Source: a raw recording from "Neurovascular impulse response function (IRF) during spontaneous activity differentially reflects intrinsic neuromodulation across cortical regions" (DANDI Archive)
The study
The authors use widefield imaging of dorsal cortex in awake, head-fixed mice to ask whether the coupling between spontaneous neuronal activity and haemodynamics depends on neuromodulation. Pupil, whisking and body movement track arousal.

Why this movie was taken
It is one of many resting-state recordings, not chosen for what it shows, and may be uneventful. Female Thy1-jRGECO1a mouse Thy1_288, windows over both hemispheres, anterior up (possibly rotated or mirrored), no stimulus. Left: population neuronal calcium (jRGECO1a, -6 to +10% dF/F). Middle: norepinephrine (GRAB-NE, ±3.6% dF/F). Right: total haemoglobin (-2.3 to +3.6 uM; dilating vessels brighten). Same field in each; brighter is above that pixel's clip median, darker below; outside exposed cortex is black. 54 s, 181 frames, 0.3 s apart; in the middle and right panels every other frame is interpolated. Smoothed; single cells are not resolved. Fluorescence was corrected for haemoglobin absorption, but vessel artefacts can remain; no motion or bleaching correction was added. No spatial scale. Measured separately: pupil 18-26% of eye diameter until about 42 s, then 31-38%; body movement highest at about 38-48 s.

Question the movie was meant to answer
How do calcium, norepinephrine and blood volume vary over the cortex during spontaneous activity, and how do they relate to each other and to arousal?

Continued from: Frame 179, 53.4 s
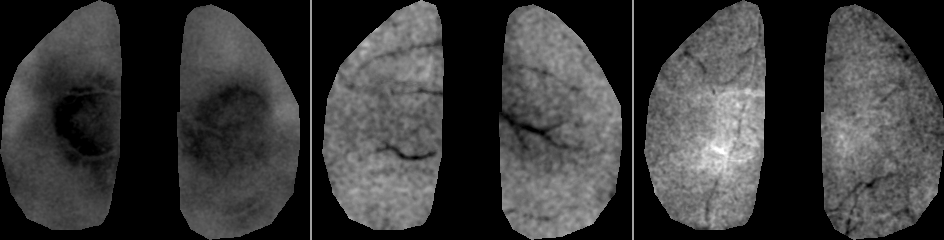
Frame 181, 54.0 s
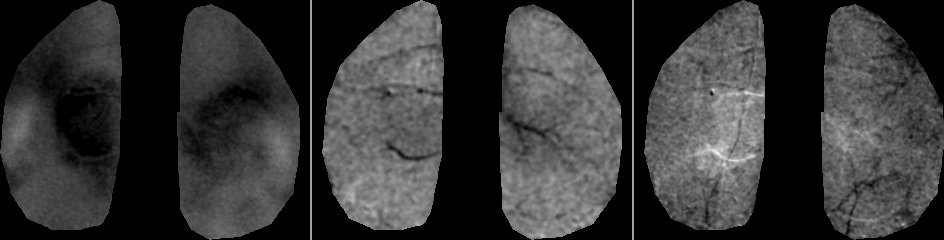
Medial excitatory neurons remain quiet as small lateral patches of neurons become active in both hemispheres, so the recording ends in one of the lateral-over-medial patterns that recurred before movement. Lateral calcium weakened at 53.7 s, then rose by 54.0 s to about 1% above median in mirrored patches, farther posterior than at 53.4 s. The lull deepened inside one medial rim and extended anterolaterally; in the other hemisphere it contracted toward an anterior arc. Shared thalamic or callosal drive could pair the lateral patches, while local circuits shape each lull.

Diffuse medial blood volume kept fading in the more responsive hemisphere, but a few continuous branches stand out more sharply. Pial arteries may be relaxing more slowly than the tissue bed beneath them, although slight movement could sharpen their edges.

GRAB-NE stayed slightly below median, so its recent fall has held, though its vessels remain dark. Surrounding blood volume dropped again despite this, which weakens the earlier suggestion of relief from norepinephrine-driven constriction.

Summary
Excitatory neurons in dorsal cortex fire in short bursts and lulls that are largely shared between hemispheres, probably under common thalamic or callosal drive shaped by local circuits. Their activity can relax nearby arterioles, while norepinephrine from the locus coeruleus may alter excitability and vessel tone. Three slow phases stand out. From about 3 to 20 s the pupil was 20–26%, GRAB-NE was mostly at or above median after a low start, and medial bursts came at 3.3–3.9, 4.8–6.6, 12.3–12.6 and 18.6–19.2 s. From 21.6 to 38 s the pupil shrank to 18–22%, GRAB-NE sat about 1–2% below median, medial neurons were mostly quiet, and lateral bursts were prominent (22.8, 27.6 s) with a weak medial one at 34.2 s. From 38.7 s, as movement rose, medial neurons fired strongly for about 12 s, joined by posterior cortex; branching arteries dilated over them by 40.2 s, and GRAB-NE rose to about 2% by 43.8 s as the pupil enlarged to 38%. After movement ended, medial calcium fell at 50.4 s and deepened by 53.4 s; GRAB-NE fell only after 52.2 s.

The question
The movie answers this partly. Calcium varied most, in bilateral but unequal patches; medial and lateral cortex rose and fell together more often than they alternated. Averaged over 2 s, medial calcium followed body movement (r about 0.86), and every strong medial burst fell in a period of raised movement. Norepinephrine was more uniform and followed the pupil (r 0.88, and 0.89 before 38 s alone); another recording of this mouse shows both relations. Blood volume had two parts. Broad swings ran over most of the cortex, higher anteriorly when GRAB-NE was low, which fits norepinephrine-driven constriction but does not prove it. On top of them, medial blood volume relative to its surroundings followed local calcium by about 0.6–1.2 s (r about 0.8–0.86), at rest as well as during movement; during the aroused episode dilation coexisted with high norepinephrine. Fast GRAB-NE flickers opposite to blood volume (1.8, 13.8 s) are probably residual absorption or movement, since a norepinephrine-insensitive sensor in another mouse shows similar opposition. One 54 s clip with one strong arousal episode cannot establish cause.

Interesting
First, the medial territory has a sharp lateral rim that repeatedly falls further than its interior (10.8, 21.6, 36.3 s) and rebounds with it, with a weaker counterpart opposite. It may mark a cortical area with strong recurrent or thalamic coupling; its link to movement suggests limb or trunk sensorimotor cortex. I am fairly confident of the pattern, less of the cause; atlas registration, sensory mapping and thalamic silencing would test it.

Second, brief bursts moved medial vessels too. After 18.6 and 34.2 s, medial blood volume gained about 0.6–1.1 uM relative to its surroundings, at least as much as a linear response fitted to the quiet period predicts, but broad swings hid it. Similar separation of local and global haemodynamics is known from visual cortex [PMC4922613]. Confidence is moderate, because only a few bursts occurred and the fit included them; optogenetic bursts of graded duration would test it.

Third, movement and arousal came apart. Medial firing fell as movement stopped, while the pupil was still about 35% and GRAB-NE still high; norepinephrine fell 2–3 s later. Movement-related input may therefore sustain medial firing more than norepinephrine does. Confidence is low from one offset; aligning many offsets, with locus coeruleus stimulation at rest and silencing during movement, would separate the two.

